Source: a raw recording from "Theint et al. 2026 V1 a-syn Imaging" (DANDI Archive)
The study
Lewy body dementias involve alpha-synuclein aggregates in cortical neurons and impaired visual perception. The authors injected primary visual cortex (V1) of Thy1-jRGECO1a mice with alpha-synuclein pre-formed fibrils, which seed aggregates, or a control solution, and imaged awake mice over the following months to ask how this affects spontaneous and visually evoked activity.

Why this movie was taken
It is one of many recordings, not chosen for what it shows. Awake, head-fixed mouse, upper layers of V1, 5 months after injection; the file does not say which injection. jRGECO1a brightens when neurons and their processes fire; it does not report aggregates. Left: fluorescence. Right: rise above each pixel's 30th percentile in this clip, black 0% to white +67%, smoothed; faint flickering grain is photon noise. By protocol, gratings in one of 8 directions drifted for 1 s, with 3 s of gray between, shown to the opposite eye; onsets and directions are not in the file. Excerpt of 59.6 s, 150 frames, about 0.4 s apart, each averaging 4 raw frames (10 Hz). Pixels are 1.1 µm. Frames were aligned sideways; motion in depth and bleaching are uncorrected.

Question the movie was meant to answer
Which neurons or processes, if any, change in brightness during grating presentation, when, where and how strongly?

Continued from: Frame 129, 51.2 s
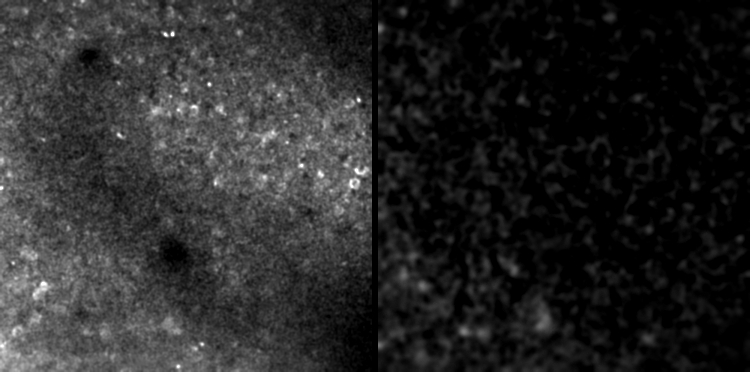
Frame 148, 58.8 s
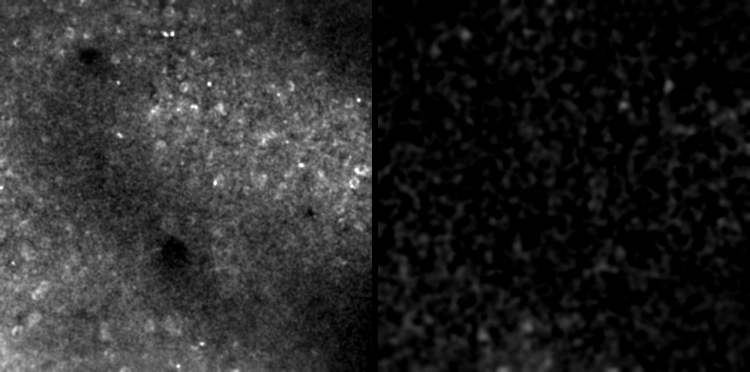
Neuropil beyond the vessel still rises with the beat, between bursts by single neurons. At 51.6 and 52.0 s the corner cell is strong, joined at 52.0 s by cells at the patch's far margin and in the dark band, off the beat and with little diffuse rise, so probably spontaneous. By 52.4 s only a few moderate rises remain. A separate neuron near the tissue's edge rises weakly at 53.6 s, also off the beat.

At 54.4 and 54.8 s the neuropil is up by about 13%, spreading weakly into the bright patch, and back at its usual level by 55.2 s; onset and duration fit the predicted grating. A patch-margin cell is strong at 54.4 s, and the neuron just below the lower vessel gap is weakly raised. At 55.6 s the field dips about 9% below baseline, again just after the predicted grating.

At 58.4 s, on the beat, neuropil rises weakly, about 6%, and is already fading at 58.8 s. The cell below the gap is faintly up at 58.4 s, and the site that remains at 58.8 s is its neighbour. Response strength differs from one grating to the next; differing directions could explain this, as could arousal or adaptation.

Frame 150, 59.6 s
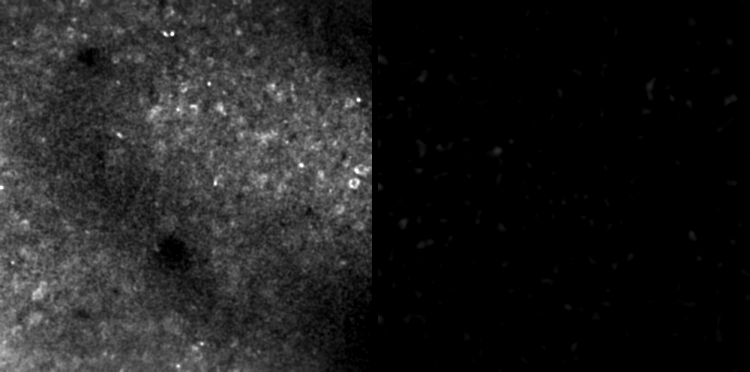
The last weak shared rise, from 58.4 s, dies away: at 59.2 s dendrites and axons are barely raised, only toward the tissue's edge beyond the vessel, and by 59.6 s no neuropil or cell stands out. Fluorescence there is then about 9% below its usual level. Cell outlines in the bright patch stay distinct, so blur does not explain the dark map. It is another dip soon after a predicted grating, and could be suppressed firing or a change in blood absorption.

Over the clip, neuropil beyond the vessel rose in all 15 windows of the 4 s beat, from 2.4 to 58.4 s, most strongly at 6.4, 22.4 and 42.4 to 43.2 s and least at 46.4 s. The large event at 16.0 s fell off it. Cell and process patterns were more alike in windows eight cycles, or 32 s, apart than in other pairs, as expected if eight directions were shown in a fixed order. Visual drive is therefore very likely, although grating times are not in the file and arousal locked to each grating could add to it. Baseline fell by only a few percent, so bleaching was slight, and nothing here identifies the injection.

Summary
Excitatory neurons in the upper layers of V1 receive shared input through a dense neuropil of dendrites and axons, but only a few fire strongly at once. jRGECO1a follows the calcium that enters as they fire. Neuropil beyond the vessel rose every 4 s, in all 15 predicted windows from 2.4 to 58.4 s, usually for 0.4–1.2 s. It peaked about 10–23% above its usual level in most, least at 46.4 and 58.4 s (5–6%). The bright patch changed about a third as much on average. One large, widespread event, at 15.6–16.4 s, fell off this beat. Between windows, single neurons flared for a few frames and faded as calcium was cleared. Cell bodies often outlasted the neuropil, and different neurons led different events. Six times fluorescence dipped 9–19% below its usual level beyond the vessel, each time soon after a predicted grating, at 8.0–9.2, 19.6, 31.2–32.4, 47.6–48.4, 55.6 and 59.6 s. Cell outlines stayed distinct, so defocus explains these dips poorly. Responses continued to the end of the clip, and the baseline drifted by only a few percent.

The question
The movie answers this largely, but without a stimulus log. The neuropil beyond the vessel changes with the gratings: about 12% higher in the predicted windows than between them, against 4% in the bright patch and 2% across the dark band. The 4 s rhythm is the strongest in the trace, and shifting cycles at random never reproduced it. It is absent from this mouse's black-screen recording a month earlier and present in two other mice viewing gratings, though not dominant in every grating recording. Windows 32 s apart recruited more similar cells and processes than other pairs, so responses probably depend on direction, with eight directions in a fixed order. The clearest responding neuron lies just below the lower vessel gap: it rose in the windows from 14.4, 18.4, 34.4, 38.4, 42.4 and 50.4 s, on average about 20% more than its surroundings. Most other active cells fired in only some windows, or between them, some reaching the map's +67% ceiling. In layer 2/3 of mouse V1, neuropil is known to follow gratings more reliably than single neurons [PMC5519560]. Onset times are inferred to within a frame, arousal or movement locked to each grating cannot be excluded, no direction can be assigned to a cell, and the clip says nothing about the injection's effect.

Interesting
1. Grating-locked neuropil rises favoured tissue beyond the vessel. This could reflect the retinotopic zone the screen covers, or differences in depth or labelling. I am sure of the pattern and unsure of the cause. Mapping receptive fields there and repeating at several depths would test it.

2. Different neurons joined successive windows, yet patterns eight cycles apart resembled each other. This points to direction tuning on top of spontaneous firing. I am fairly sure of the similarity, which is small (mean correlation 0.05, against −0.07 with the order shuffled). Aligning traces to grating direction, pupil size and running would separate tuning from arousal.

3. The field dipped below baseline soon after some predicted gratings. It could be suppression after the stimulus, more blood absorbing light, or movement. I am sure of the dips and their timing and unsure of the cause. Imaging a calcium-insensitive label in the same neurons, with running and pupil recorded, would test it.

